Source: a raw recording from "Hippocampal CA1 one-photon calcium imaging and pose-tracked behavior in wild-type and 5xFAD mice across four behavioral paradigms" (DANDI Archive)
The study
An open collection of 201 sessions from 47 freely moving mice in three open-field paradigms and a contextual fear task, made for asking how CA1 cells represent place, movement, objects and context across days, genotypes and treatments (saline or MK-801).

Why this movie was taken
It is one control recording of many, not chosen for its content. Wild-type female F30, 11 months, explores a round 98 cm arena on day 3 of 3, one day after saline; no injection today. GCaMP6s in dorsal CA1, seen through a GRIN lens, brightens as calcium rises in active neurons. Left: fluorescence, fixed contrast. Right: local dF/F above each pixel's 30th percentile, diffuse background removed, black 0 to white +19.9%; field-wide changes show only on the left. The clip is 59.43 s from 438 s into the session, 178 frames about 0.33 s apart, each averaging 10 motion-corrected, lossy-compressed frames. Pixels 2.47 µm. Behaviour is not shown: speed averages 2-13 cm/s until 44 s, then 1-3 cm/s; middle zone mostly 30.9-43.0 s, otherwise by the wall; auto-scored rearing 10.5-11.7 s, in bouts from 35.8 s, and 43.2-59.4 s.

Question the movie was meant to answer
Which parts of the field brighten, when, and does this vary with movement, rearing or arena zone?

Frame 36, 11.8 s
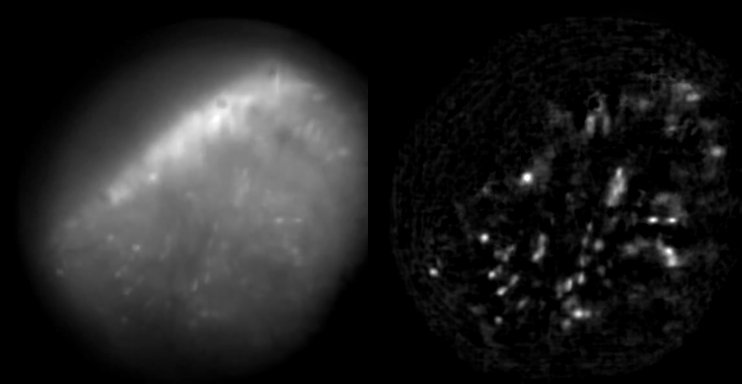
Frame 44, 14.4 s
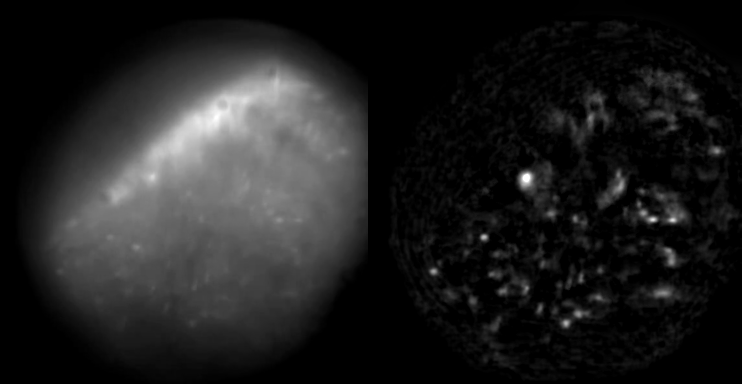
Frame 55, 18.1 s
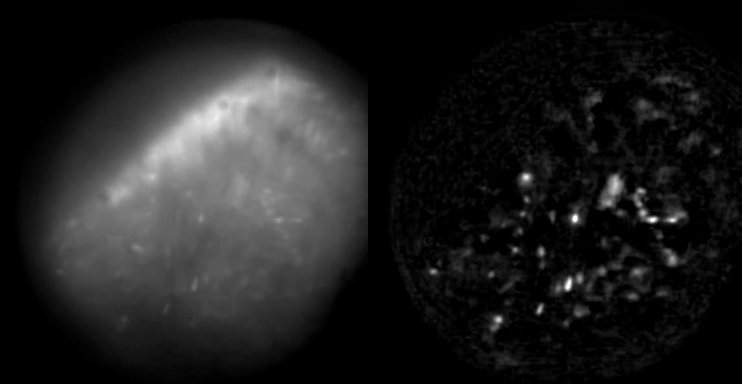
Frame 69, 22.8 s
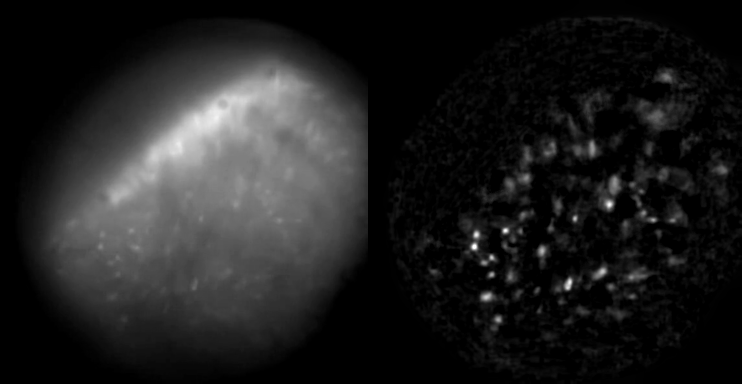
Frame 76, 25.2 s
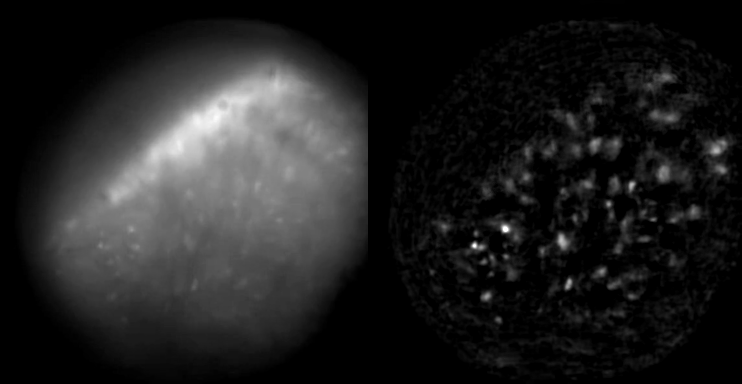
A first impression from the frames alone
About nine sources switch on within one 0.33 s step while the mouse moves by the wall. Most other onsets outside the 30-36 s run are staggered, but at 18.5 s about nine sources brighten between two consecutive frames, and some halve within one to two seconds. Sideways displacement is far too small to produce it and no rearing or zone change is scored. Synchronous CA1 ensembles outside rest have been described in other work; here the partial spatial clustering of members is the unusual part. Neuropil shared between neighbouring pixels or a brief focus change could mimic clustering.

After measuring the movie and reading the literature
Hippocampal spots brighten together, but not unusually
As a mouse walked slowly by the wall, eight or nine spots in its hippocampus brightened within about two thirds of a second together with a broader glow, but similar bursts occurred in all five movies examined and the apparent clustering of the spots did not hold up.

The first reader saw about nine sources switch on between two frames at 18.5 s while the mouse moved by the wall. The brightening is real: 9 of 157 right-panel peaks jump between frames 55 and 56, and separate background removal on the left panel finds 8, or 7 after merging neighbours. The image does not shift or sharpen, nothing dims, and the jumps survive annulus subtraction. Caption speed is about 5 cm/s, with no rearing or zone change scored.

What does not hold is that it is one sharp step, or unusual. Seven of the nine were already rising one step earlier, and step centres span 0.29 s. Each movie frame averages ten, so tighter synchrony is untested and cannot be tested on this file. The event is the clip's largest only at strict thresholds; it ranks second to frame 102 with the left-panel detector. Eight or more onsets somewhere in the clip has P between 0.07 and 0.68, depending on how the background rate is smoothed. At this step alone P is below 0.001, so independent onsets fit poorly locally, but the step was chosen after viewing. The four other movies opened have 101 steps with six or more onsets between them.

The clustering, which the reader called the unusual part, is not robust. It is strong on right-panel peaks (p = 0.002) and absent with the left-panel detector (p = 0.32, or 0.77 when sites are matched for glow). That second test is conservative, so weak clustering is not excluded. The left panel shows why members might look grouped: a patch about 190 µm wide brightens by 4.1% in the same step, its largest single step, and six of eight members lie in the brighter 30% of that map. Such glow under co-onsets is common, in 4 of 8 steps here and 48 of 101 elsewhere. The same patch is brighter again about 5 s later, and the members do not rise together again.

The best account is an ordinary brief rise in local CA1 activity, cells plus diffuse signal, perhaps with some chance coincidence. That it is neuropil or out-of-focus cells is inferred; the cause is untested. Synchronous CA1 firing during movement is known at millisecond resolution (PMC12517686), leaving only this instance as new. The record as read does not mention it, and no source paper was found.

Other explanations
1. Chance coincidence of independent onsets. For: the clip-wide P values above, circular-shift P = 0.19 at 20 and 30/255, no recurrence of members. Against: circular-shift P = 0.001-0.008 at 40-50/255, 0.0005-0.0015 without the busy run, the low local P, and the largest glow step. About 20% as the whole account.
2. Neuropil bleed-through counted as separate cells. For: every annulus rises too (0.3-7.7 raw units), and one member (199,153) keeps only 2.0%. Against: 10 of 11 discs keep z of at least 4.4. It may explain one or two members. About 5% as the whole account.
3. Brief focus change. For: the global mean rises from 52.6 to 54.4 around this step. Against: sharpness falls slightly, shifts are tiny, nothing dims, and decay times differ between members. Depth change was not measured directly. About 3%.
4. Projection, averaging, compression or excerpting. Averaging 10 frames can make onsets up to 0.3 s apart look simultaneous, and display damping and thresholds affect the count of nine. The excerpt is 59 s of about 12 min, so rarity cannot be judged. These could create the apparent simultaneity but not the rises, which are in the left panel too; the frame-to-frame change at this step (1.22) is not extreme. About 2% for the rises themselves.

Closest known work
Nearest: PMC12517686 (opened in part). Voltage imaging shows CA1 pyramidal ensembles, median 42% of imaged cells, firing within about 25 ms during locomotion and immobility in a novel track, outside contralateral ripples. Same: CA1 co-activation during movement. Different: spikes and 846 events; here 0.33 s calcium bins, one event, 9 of 157 peaks, a third-day arena. What is left as new: only this one instance.
PMC12933062 (opened in part): two-photon imaging in freely moving mice finds no anatomical clustering of CA1 place fields and notes possible bleed-through in earlier cluster claims. It concerns tuning, not momentary co-onset.
PMC6338468 (opened in part): microendoscopic striatal imaging with synchronous neuropil activation around and preceding somata. Same mixed glow and cell signal; different region and cells.
PMC8775446 (opened in part): one-photon CA1 imaging in free exploration; passages read do not report such events.

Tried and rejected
A z-only counter flagged frames 57 and 115 with 17-22 sources; a bright-tissue mask with a persistence test cut these to 1 each, so they were rejected as counting noise. A minimum peak spacing of 8-12 px on the clip-maximum map lowered the event to 4-6 sources and P rose to 0.03-1.0. This goes against the finding; neighbour suppression is a likely reason but was not tested, and per-frame linking gives 7. An earlier source detector gave 8 of 188 against a surrogate 95th percentile of 8. F37 frames 56-58 gave up to 12 co-onsets 5 px apart, one large blob split into peaks, not a repeat. My first slow-rate P of 0.40 included the event in its own local rate; a check replaces it. The null sites in a check pool repeated onsets of the same source, which makes random sets look tighter, so its clustering test is conservative.

